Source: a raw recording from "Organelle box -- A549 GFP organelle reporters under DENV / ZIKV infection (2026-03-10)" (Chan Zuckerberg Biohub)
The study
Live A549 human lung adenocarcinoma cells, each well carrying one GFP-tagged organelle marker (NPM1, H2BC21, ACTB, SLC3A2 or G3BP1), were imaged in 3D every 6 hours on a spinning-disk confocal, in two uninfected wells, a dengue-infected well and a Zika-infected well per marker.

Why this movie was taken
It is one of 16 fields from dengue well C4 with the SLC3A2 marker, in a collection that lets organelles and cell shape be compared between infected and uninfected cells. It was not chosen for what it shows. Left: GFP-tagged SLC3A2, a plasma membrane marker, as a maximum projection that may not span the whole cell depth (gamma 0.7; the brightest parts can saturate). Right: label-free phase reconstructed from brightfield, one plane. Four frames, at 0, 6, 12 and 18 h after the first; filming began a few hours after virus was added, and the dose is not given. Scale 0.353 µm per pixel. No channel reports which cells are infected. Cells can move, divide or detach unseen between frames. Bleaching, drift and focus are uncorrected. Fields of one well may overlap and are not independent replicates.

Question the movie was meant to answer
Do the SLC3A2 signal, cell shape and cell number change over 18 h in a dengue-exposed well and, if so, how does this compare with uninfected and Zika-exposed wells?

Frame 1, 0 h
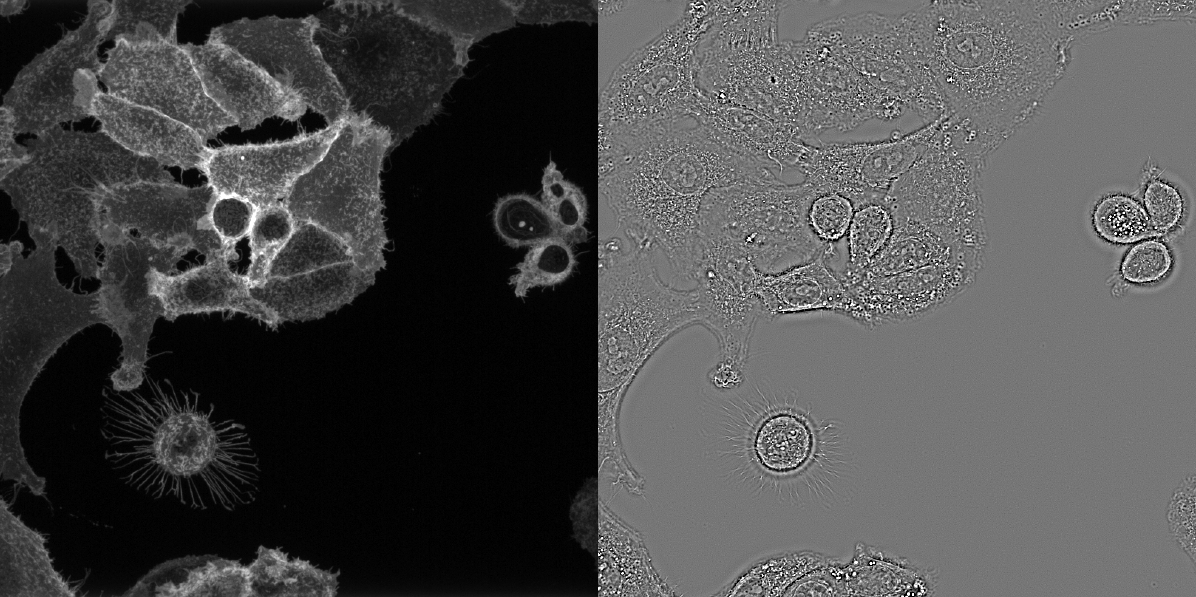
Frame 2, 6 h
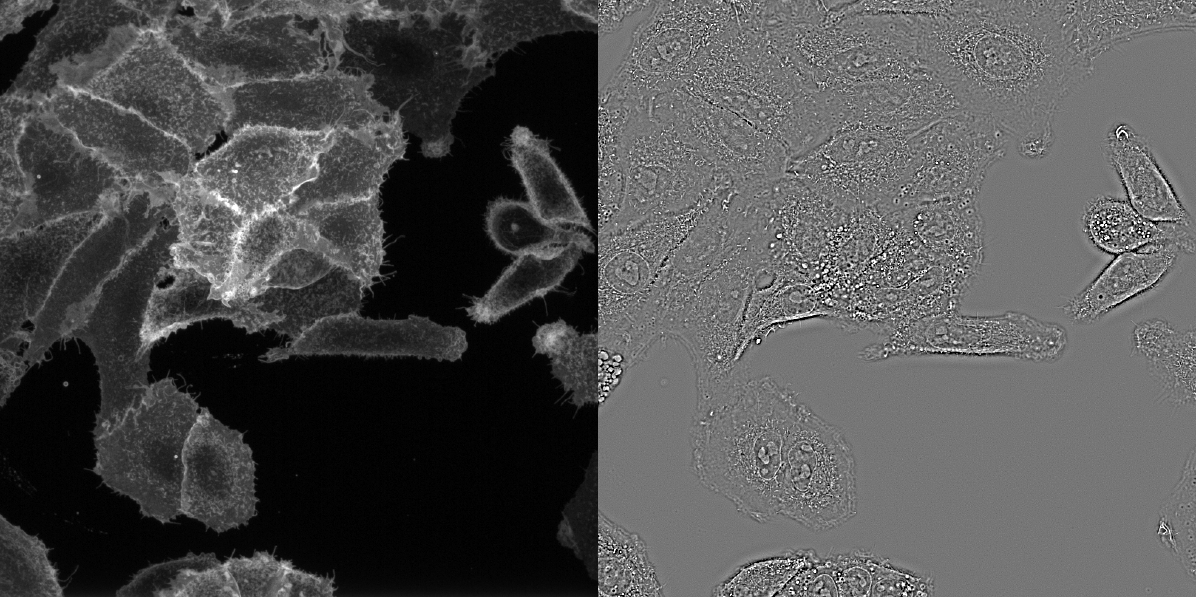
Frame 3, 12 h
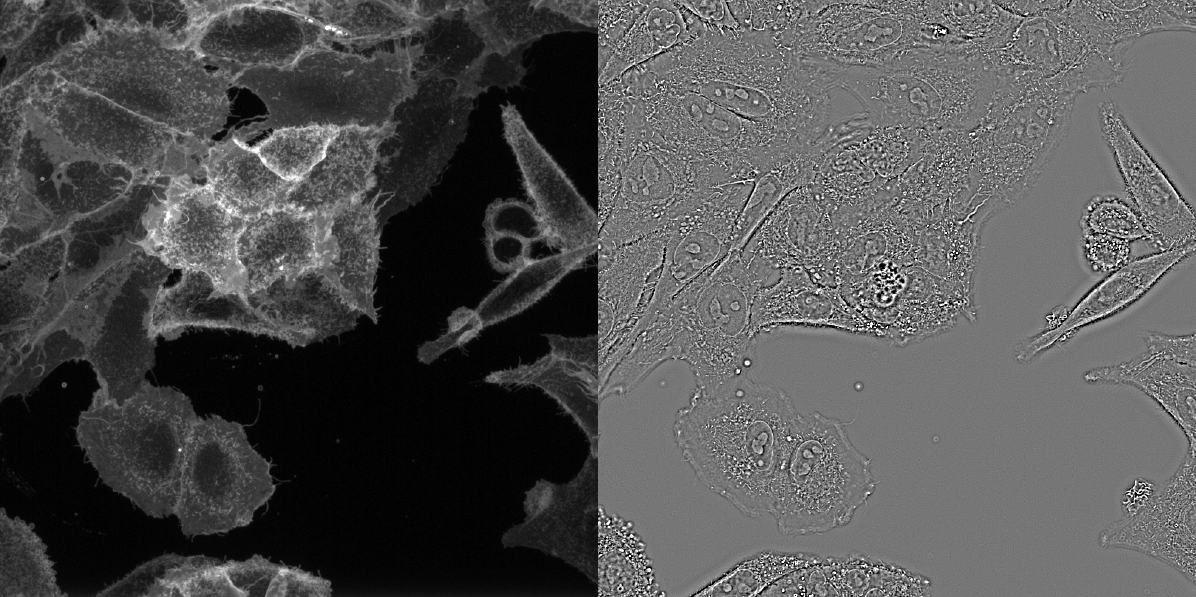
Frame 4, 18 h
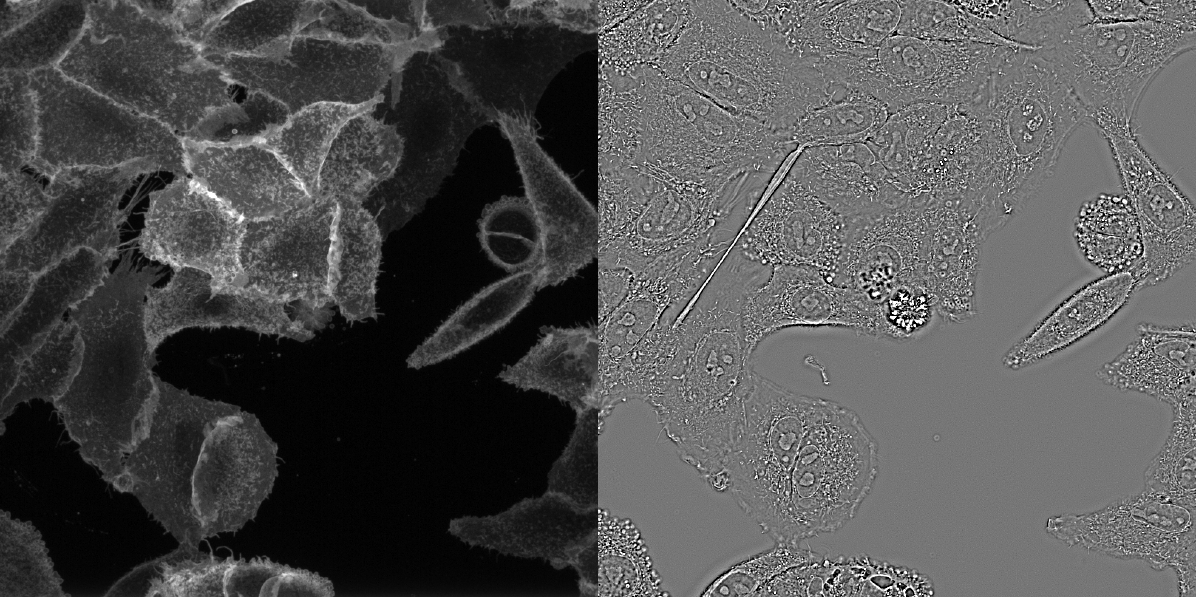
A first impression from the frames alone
Round cell goes from internal SLC3A2 spots to two lobes to one septated body. Shown: two internal spots, then one, then two unequal compartments, then a single round outline crossed by a curved SLC3A2-lined septum, while both partners spread beside it. The return from lobed to round is unusual for simple division. Inference: a curved partition inside a shared outline fits cell-in-cell invasion (entosis), as well as an unspread doublet, failed separation, or a blebbing cell with a membrane compartment. Early internal spots may or may not be the seed of the compartment.

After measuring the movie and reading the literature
A rounded cell becomes a tight cell pair
One rounded lung cancer cell in a dengue-exposed well most likely divided unseen between 6 and 12 hours, and its two daughters stayed rounded and pressed together so that their shared wall looks like a partition; broadly similar pairs appear in both uninfected fields examined.

What cannot be tested comes first. There is no DNA channel, z-stack, infection marker or frame between 6 and 12 h, and this is one cell. Division is inferred, not seen.

The first reader's sequence is real. One cell of an isolated trio stays round while its partners spread. It has one dark interior with two SLC3A2 spots at 0 h, one spot at 6 h, two compartments at 12 h, and at 18 h a nearly round body crossed by one septum. The septum is continuous, reaches the rim at both ends and has a matching line in phase. Saturation and bleaching do not explain it. The projection covers only part of the depth, so it could hide overlap and distort areas and contact width; it is less likely to have made a line that the single-plane phase also shows.

Cell-in-cell invasion is not supported. An engulfed cell should give a closed contour in a crescent-shaped host. Here two similar half-discs share one flat contact and each keeps a free edge, and no further membrane is found inside either; the same measure does detect the early spots. Early invasion outside the imaged slab remains possible.

A division followed by poor spreading fits better (about 80%). Interior slice area falls only 4-8% from 6 to 12 h as one compartment becomes two, and the contact then thins from 2.1-2.5 to 0.7-1.4 µm. Against this, the area rises 29-32% from 12 to 18 h, which pressing together alone does not predict; a change in height or focus may.

Septated pairs of broadly this kind occur in 3 of 5 other movies, found by eye: both uninfected fields and DENV_6. In both uninfected fields one cell is followed from a single-looking state to a septated pair that spreads. Only in uninfected2_9, whose cell also has bright internal patches, is one nucleus clear beforehand. So internal spots and a partitioned outline do not require virus. But these pairs are larger and flatter, and the full order (lobed, then rounder, still round at 18 h) is seen in 0 of 5. That persistence could reflect stress, weak attachment or early death; its cause is untested.

The record reports none of this and has no paper. The nearest opened work describes adhesion between daughters before spreading (PMC10104879); mitosis-linked entosis is known in other lines (PMC5505699). Nothing beyond one slow-to-spread pair is left as new. I score it as ordinary biology.

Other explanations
1. Two unrelated cells, one arriving unseen between 6 and 12 h: about 6%. Both original partners are still accounted for and interior area does not jump at 12 h, but lineage is unseen.
2. Entosis or another cell-in-cell state: about 5%. For: mitosis-linked entosis, including one daughter entering the other, is reported in other lines (PMC5505699). Against: no closed inner contour; two similar half-discs, each with a free rim; the contact is a chord. Early invasion above or below the projected slab is not excluded.
3. Failed or incomplete cytokinesis with a bridge: about 4%. The septum is continuous in the slab; a bridge elsewhere is untested.
4. A dying blebbing cell with a fold: about 4%. For: blebs and granular interior. Against: separately rimmed compartments at 12 h; the area grows. No viability dye.
5. Artefact of saturation, drift or projection: about 1%. The phase panel, a separate single-plane channel, carries the line. Projection could, however, create or hide overlap at the ends of the septum and alter the apparent areas and contact width.
Early spots: probably internal SLC3A2 membrane (Golgi, endosome or infold); inferred. Not shown to seed the partition.

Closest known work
PMC10104879 (opened, passages), nearest: mitotic cells reduce matrix adhesion and strengthen adhesion to neighbours; it discusses adhesion between the two daughters before spreading, and says daughters then spread. Same: rounded daughters adhering. Differs: force measurements, mainly HeLa; no SLC3A2, no virus, no pair staying round for hours.
PMC5505699 (opened, passages): mitosis-driven entosis; reports reduced post-mitotic spreading when Rap1 is inhibited, and daughters engulfing each other after Cdc42 depletion. Same: round, poorly spread daughters. Differs: real engulfment, in 16HBE, MCF7 and HCT116; none shown here.
PMC11490712 (opened, passages): CD98/SLC3A2 pairs with LAT1 in interphase and mitosis; LAT1 is also on Golgi and ER. Makes internal SLC3A2 signal plausible; does not describe these spots.
PMC3966871 (not opened; listing only): dengue-infected A549 proteome.
Left as new: only that one pair was still round at 18 h, which is not enough for a finding.

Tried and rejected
Looked for a closed inner ring or second membrane inside the compartments: none at 12 or 18 h; the same measure detects the 0 and 6 h spots.
Tested area conservation at five thresholds: holds from 6 to 12 h, fails from 12 to 18 h.
Looked for saturation, bleaching or repeated frames: none.
Septum versus free-rim intensity to count membranes: rejected, because the rim is a sloping surface spread by projection.
An outline-solidity script failed on an old library; the edge list in a check was clipped and gives only a rough left notch.
DENV_6 pair re-checked: septated and rounded at 0 h, more polygonal at 6-12 h, and part of a rounded three-compartment cluster at 18 h. Similar, but in a crowded sheet.
Literature searches for re-compacting doublets and entosis in A549 gave no direct match.
Not done: a blind count of doublets per condition.

